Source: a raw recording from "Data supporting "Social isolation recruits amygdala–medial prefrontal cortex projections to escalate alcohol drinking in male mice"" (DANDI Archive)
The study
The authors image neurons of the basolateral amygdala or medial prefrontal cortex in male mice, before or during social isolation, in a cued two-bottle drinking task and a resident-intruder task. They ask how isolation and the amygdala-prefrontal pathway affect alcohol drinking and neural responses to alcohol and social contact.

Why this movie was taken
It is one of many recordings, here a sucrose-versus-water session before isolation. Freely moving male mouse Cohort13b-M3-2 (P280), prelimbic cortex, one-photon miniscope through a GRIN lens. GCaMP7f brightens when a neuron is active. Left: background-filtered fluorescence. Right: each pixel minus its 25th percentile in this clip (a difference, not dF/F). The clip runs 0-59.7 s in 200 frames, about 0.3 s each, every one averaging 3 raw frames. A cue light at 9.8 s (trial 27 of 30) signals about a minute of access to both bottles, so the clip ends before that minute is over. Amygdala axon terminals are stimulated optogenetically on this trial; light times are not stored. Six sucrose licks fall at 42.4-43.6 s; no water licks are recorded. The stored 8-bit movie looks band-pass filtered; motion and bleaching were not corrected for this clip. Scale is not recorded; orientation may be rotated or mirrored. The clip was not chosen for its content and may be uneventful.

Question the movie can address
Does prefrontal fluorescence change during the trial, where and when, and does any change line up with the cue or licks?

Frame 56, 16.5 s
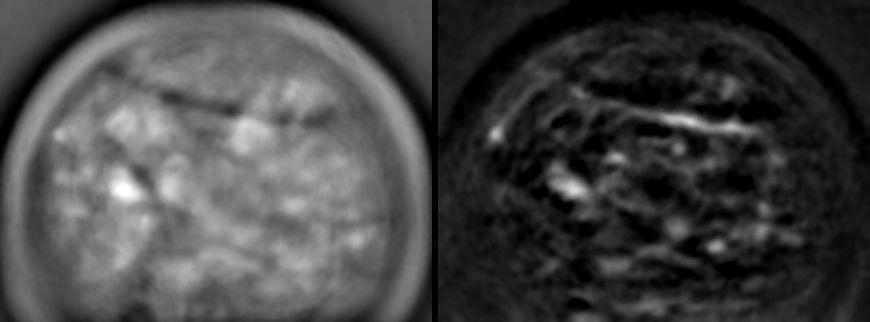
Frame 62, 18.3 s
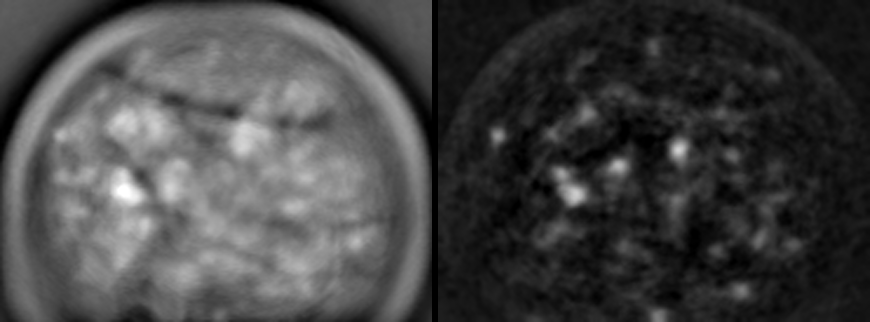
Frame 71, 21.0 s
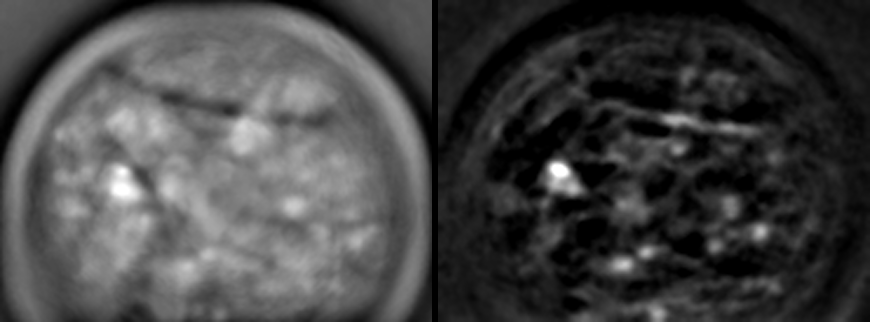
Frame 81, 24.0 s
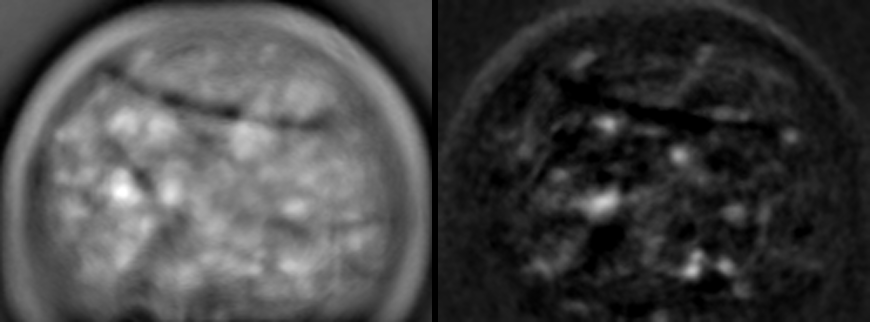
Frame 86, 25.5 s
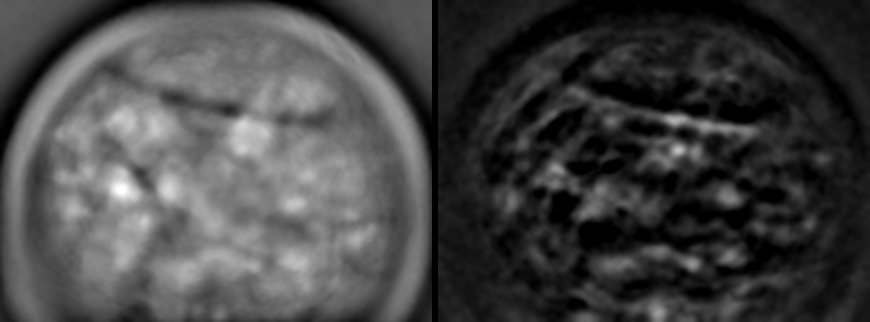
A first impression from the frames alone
Repeated fixed-order handover between two adjoining left-side neurons, with a third first step just before the clip ends. Seen: the source next to the branch peaks near 17.7 s, and its smaller upper-left neighbour peaks near 21.0 s. The order repeats with a peak near 45.6 s and the neighbour dominant by 48.0-48.6 s. The branch-side source, or one at nearly the same place, brightens again near 58.2 s and is fading by 59.7 s, before any clear rise in the neighbour. Established: optical crosstalk between close cells gives near-zero-lag signals, so a lag of 2-3 s with opposite courses argues for two sources. Inference: slow local recurrence, or staggered shared input, runs this pair in one direction with or without sucrose. The late event gives a prediction: the neighbour should rise at about 60-61.5 s in the raw recording.

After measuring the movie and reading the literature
Two neighbouring prefrontal cells light up in turn
Twice within a minute, two neighbouring spots, probably separate nerve cells, in one mouse's prefrontal cortex brightened one after the other in the same order, 2.4-3.3 seconds apart, but such a match is no better than chance once all neighbouring pairs in the field are considered.

The claim of a directed link fails the test it needs. I compared this pair's lagged correlation (0.84 at 1.2-4.2 s) with the best that any neighbouring pair in the field reaches when every trace is shifted in time at random. Chance matches it in 43% of runs, 87% after motion regression, and distant pairs reach it as often as near ones (14 of 7154 against 1 of 470). The other deciding tests, the 30-trial session and light timing, cannot be run here.

What is seen remains. Two bright sources sit beside the short dark vessel branch. The branch-side one (A) swells first; its upper-left neighbour (N) stays dark until A is fading, then lights abruptly. This happened twice: A at 17.7 and N at 21.0 s, then A at 45.9 and N at 48.3 s, and it is the only one of seven neighbouring handovers in this field to survive motion regression. That is 2 of 2 N events, in one pair of one movie.

They are probably two cells. Their centres stay within a few pixels across events and both appear as separate maxima during each handover. Tissue moves by up to 1.9 px and N lies on a sensitive flank (its trace correlates 0.42 with vertical shift), but displacing the median image by the measured shifts gives at most 6 units at N against 24-27 observed. A single free spot fits some frames better, and focus changes were not measurable. Averaging three raw frames and percentile subtraction cannot create a lag of seconds; the spatial filter could exaggerate N's silence while A is bright.

A's third rise is real but under half as high, and N has not followed by 59.7 s. The prediction is untested. A's second rise begins around the six sucrose licks, its first with no recorded lick; neither begins at the 9.8 s cue. By Methods, stimulation ran from cue to bottle retraction, so both handovers probably fall inside it.

Over six clips neighbouring pairs modestly exceed chance at 1.2-4.2 s (21 against 13.8, p 0.03, motion-regressed), but also at near-zero lag, and not at 2.7-4.2 s. In another session of the same mouse the cells were not re-identified.

Ordered activity over seconds is known in medial prefrontal populations; PMC12220469 is nearest, and the source paper reports no pairwise order in the passages read. What is left as new is one pair, twice. I conclude: a genuine two-source handover, most likely ordinary staggered activity picked out by eye; the cause is inferred, not shown.

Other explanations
Local recurrent drive from A to N: about 5%. For: same order 2 of 2, adjacency. Against: n=2; family-wise p 0.43-0.87 and no near-pair advantage for this lagged correlation; a lag of seconds is very long for one synapse (established knowledge).

Shared staggered input (behaviour sequence or amygdala stimulation, which Methods put from cue to bottle retraction): about 25%, included in the 85%. For: slow lag; pairs at all distances exceed the null at near-zero lag. Against: no other detected source fired with A in both events; three fired with N. Light times are not stored, so untested.

One source moved by brain motion or focus: about 5%. Against: simultaneous separate peaks, N onsets at small displacement, motion-only control too small. For: lateral-motion correction was imperfect, N's trace correlates 0.42 with vertical shift, and focus change was not measurable.

One cell seen as two flanks of the saturated disk, or soma plus process: about 5%. Against: the right panel, computed from raw units, shows two maxima.

Processing: averaging 3 raw frames into 0.3 s blurs timing by at most about one frame, too little for 2-3 s. Subtracting a fixed percentile image cannot create a time order. The excerpt does matter: it cuts off the third event and gives only two. The band-pass surround and one-photon projection of depth can mix sources, deepen N's trough while A is bright and delay N's apparent onset; not tested on unfiltered data.

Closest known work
Nearest: PMC12220469 (passages opened): one-photon mouse mPFC through a GRIN lens; neuronal sequences with consistent order spanning several seconds in a learned task. Same: repeated order over seconds in mPFC. Differs: population sequences over many trials in a Y-maze. Left as new: only that one adjacent prelimbic pair did this twice in one drinking trial, which is not shown to exceed chance.

PMC13540613 (passages opened): reproducible trial-by-trial sequential mPFC structure in miniscope data; no adjacent-pair result in passages read.

PMC11634065 (passages opened): rat mPFC sequential activity in a timing task, stable over weeks; different task and species.

PMC12999172 (passages opened): one-photon mPFC sequences emerging after learning, replayed at reward sites; sub-second timescale.

PMC10039875 (abstract opening in search only): slice mapping of local connectivity of amygdala-projecting mPFC cells; no in vivo lags seen.

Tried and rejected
Rigid motion, duplicated frames, and saturation as the cause of two flanks. Single moving source: disfavoured, though it fits some frames better. Following the cells into rec_16131739: not re-identified.

Excess of near handovers as evidence of directed wiring: dropped. Pooled over six clips, near pairs exceed the null at 1.2-4.2 s (13 of 324 v 4.6; motion-regressed 21 of 540 v 13.8, p 0.033), but not in the 2.7-4.2 s bin (3 v 2.3; motion-regressed 8 v 8.5); far pairs also exceed it in raw traces (36 v 25.3); near pairs exceed it at 0-0.9 s too (16 v 4.7 motion-regressed); this field drops from 7 hits to 1. Several windows were tried without correction, sources include edges and split cells, and hits share sources.

Pair-level significance after selection: null. Not run: 30-trial session, unfiltered data, CNMF-E, laser timing. My two-Gaussian demixing is crude and leaves spillover.

